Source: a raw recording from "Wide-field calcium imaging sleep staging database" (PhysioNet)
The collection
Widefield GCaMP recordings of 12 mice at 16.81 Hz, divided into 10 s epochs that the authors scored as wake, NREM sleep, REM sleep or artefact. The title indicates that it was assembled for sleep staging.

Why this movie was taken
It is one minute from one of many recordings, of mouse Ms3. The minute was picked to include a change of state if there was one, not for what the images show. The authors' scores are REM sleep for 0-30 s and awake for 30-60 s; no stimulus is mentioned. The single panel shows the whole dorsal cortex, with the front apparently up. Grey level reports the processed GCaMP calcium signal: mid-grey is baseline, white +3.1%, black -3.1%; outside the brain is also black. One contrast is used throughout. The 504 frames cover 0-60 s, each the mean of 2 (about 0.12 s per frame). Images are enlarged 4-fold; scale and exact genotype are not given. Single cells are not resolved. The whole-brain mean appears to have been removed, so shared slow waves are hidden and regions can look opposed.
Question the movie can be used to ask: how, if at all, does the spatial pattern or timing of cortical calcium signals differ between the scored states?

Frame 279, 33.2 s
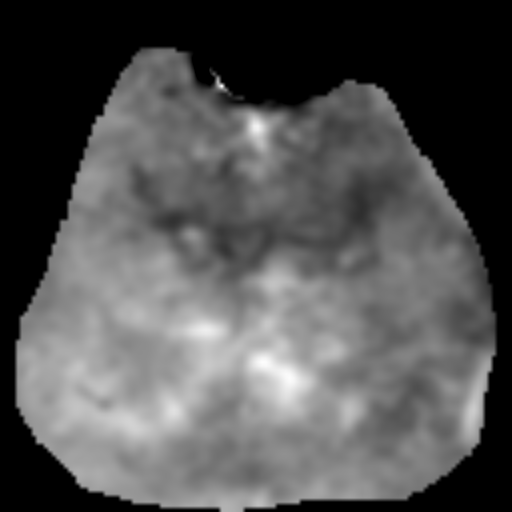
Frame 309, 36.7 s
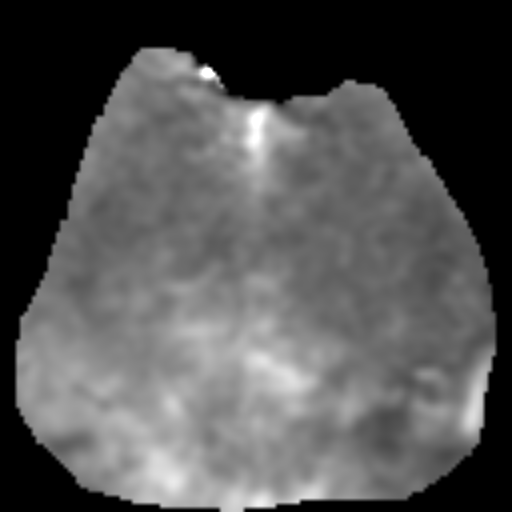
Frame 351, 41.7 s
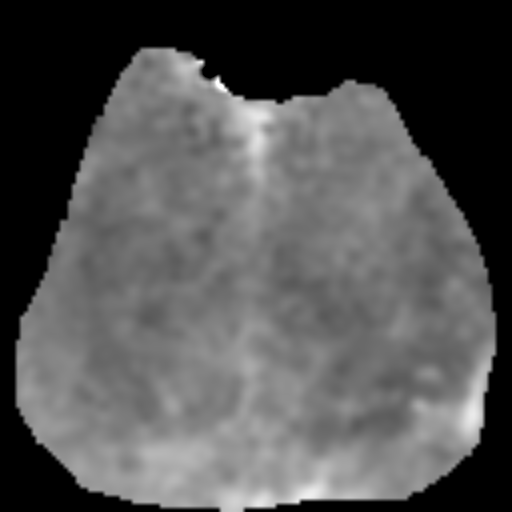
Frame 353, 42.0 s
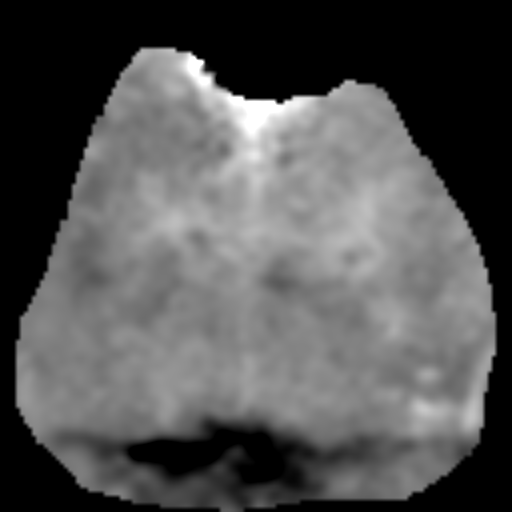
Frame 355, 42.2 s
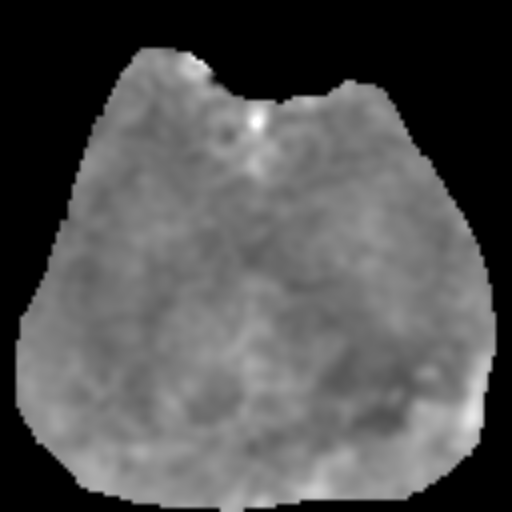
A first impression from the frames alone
At awakening the anterior low collapses within about 2 s while the posterior high outlives it by several seconds. Seen: at 34.1 s both parts of the REM map are strong. By 35.9 s the band is nearly gone and by 36.7 s barely traceable, but the posterior patches are still clear at 36.7-37.6 s and faintly present at 41.0 s, merging with their surroundings only by 41.7 s. During REM the two mostly rose and fell together. Inference: if they were one axis, or one were only the mean-removal shadow of the other, they should vanish together. Different loss rates suggest two processes, for example fast thalamic or noradrenergic recruitment of sensorimotor cortex and slower withdrawal of the REM drive to retrosplenial cortex, or vessels with different time constants. The notes describe a two-step loss but not this separation of the two components.

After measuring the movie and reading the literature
Front of REM pattern fades before back, once
As one mouse woke from REM sleep, the sharp pattern in the front of its cortex faded before the pattern behind it, but this was clear in only one of two awakenings of that mouse, and the average brightness of the two regions fell almost together.

The claim that survives is narrow: in 1 of 2 awakenings from REM sleep, both from mouse Ms3, the local pattern of the front band faded clearly before that of the posterior patches. Its cause is untested, because there is no haemoglobin signal, EMG, face video or signal before mean removal.

During REM this mouse shows a nearly fixed map, low in motor-somatosensory cortex and high in medial posterior cortex. It is absent from an all-wake movie of the same mouse. Such a REM map is already published (PMC9653484).

The evidence against the first reader's version is as follows. The mean darkness of the band does not vanish in two seconds; it plateaus at a third and ends near 41.7 s with the patches. Its 1.3 s lead at half-loss is no larger than divergences within REM (-0.16 against a range of -0.16 to 0.15).

What is seen is a loss of the band's border and texture. Measured as local pattern strength, which a uniform offset cannot alter, the band is at 0.30 and the patches at 0.86 of REM at 35.3-36.8 s. The difference reaches -0.60 against a REM range of -0.12 to 0.11, in both hemispheres. It begins before the image shifts. A pixel-weighted global regression could still reshape the map, and this cannot be checked from the processed movie.

The replicate does not agree. In Ms3_fc11, with nearly the same map (r = 0.93), regional means and local pattern reach half first in the patches and texture fades together. That reversed order is mostly within REM fluctuations. The right half of fc11 does show a late band-first divergence (-0.43 against -0.19), but the left does not. Ms7 and Ms9 show no comparable map in the movies opened.

My preferred explanation is an inference at about 40%: the REM map fades over seconds, and event-specific wake activity adds to it. The band pattern overshoots and rebounds as an added signal would. The direct test is inconclusive: two components from an independent wake movie remove the gap, while four or eight restore it. The bright frontal midline spot, which rises as the band falls, is no support, since it rises equally in REM and in fc11 without band loss. Blood is a serious rival: the map carries vessel-like lines, and REM blood volume reverses within seconds on waking (PMC7758068).

Two separate neural processes remain possible but unsupported. I found no printed comparison of these decay times, and the source paper was not available. One clear event in one mouse is a weak lead.

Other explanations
1. Residual blood-volume signal clearing at regionally different rates: about 30%. For: the map has branch-like lines, rings and abrupt borders and keeps its shape through REM; REM blood volume is large and reverses within seconds of waking (PMC7758068). Against: the different course in fc11 with the same map needs extra assumptions. Untested: no haemoglobin signal.

2. Two separable neural processes: about 12%. For: the local-pattern divergence is about five times the REM range in main, and the right half of fc11 diverges late in the same direction. Against: not repeated on the left or across whole zones in fc11, ROI means within REM fluctuations in main, and nothing separates neural from vascular.

3. Processing or image shift: about 15%. A uniform mean subtraction cannot change the zone templates, but a pixel-weighted global regression could add a structured map and reshape the band; untestable without the raw data. Shift does not explain the onset but can blur texture after 36.4 s.

The remaining few per cent is unexplained.

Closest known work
PMC9653484 (opened, passages; figures not seen): mouse mesoscale GCaMP with global signal removed by regression. Same: retrosplenial and visual cortex high and motor cortex low in REM, motor most active in wake. The Fig. 1d/e captions and the text on Supplementary Fig. 4 suggest they show this map. Differs: the passages read cover NREM-to-REM transitions and microarousals, not regional decay on waking from REM. Left as new: only the relative timing, in 1 of 2 awakenings.

PMC7758068 (opened, passages): mouse blood volume and arterioles; the REM increase reverses within seconds on waking (Fig. 4E, G). Differs: somatosensory windows, no front-back comparison.

PMC9481532 (abstract only, not opened): human fMRI, sequence of thalamic activity at arousal.

PMC11209646 (abstract only, not opened): arousal influences distinct cortical regions for voltage and blood signals, in behaving mice.

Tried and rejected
Shift as cause of onset: rejected, <=0.1 px to 35.5 s (first attempt failed on a software argument). Uniform mean removal as the whole cause: rejected by zone templates. ROI-mean lead as evidence: withdrawn, within REM fluctuations. Frontal midline rise as evidence for an added wake signal: withdrawn. Late-wake maps in the fit: collinear. Independent wake components: 2 remove the gap, 4 and 8 do not. Shift in fc11: at most 0.2 px, so not the reason for its different order. Right posterior low area: rises to about 1.4 at 35 s and stays near 0.8 until 41 s, so low areas do not all leave early. Exponential fits: not attempted, because the decay has plateaus and steps.

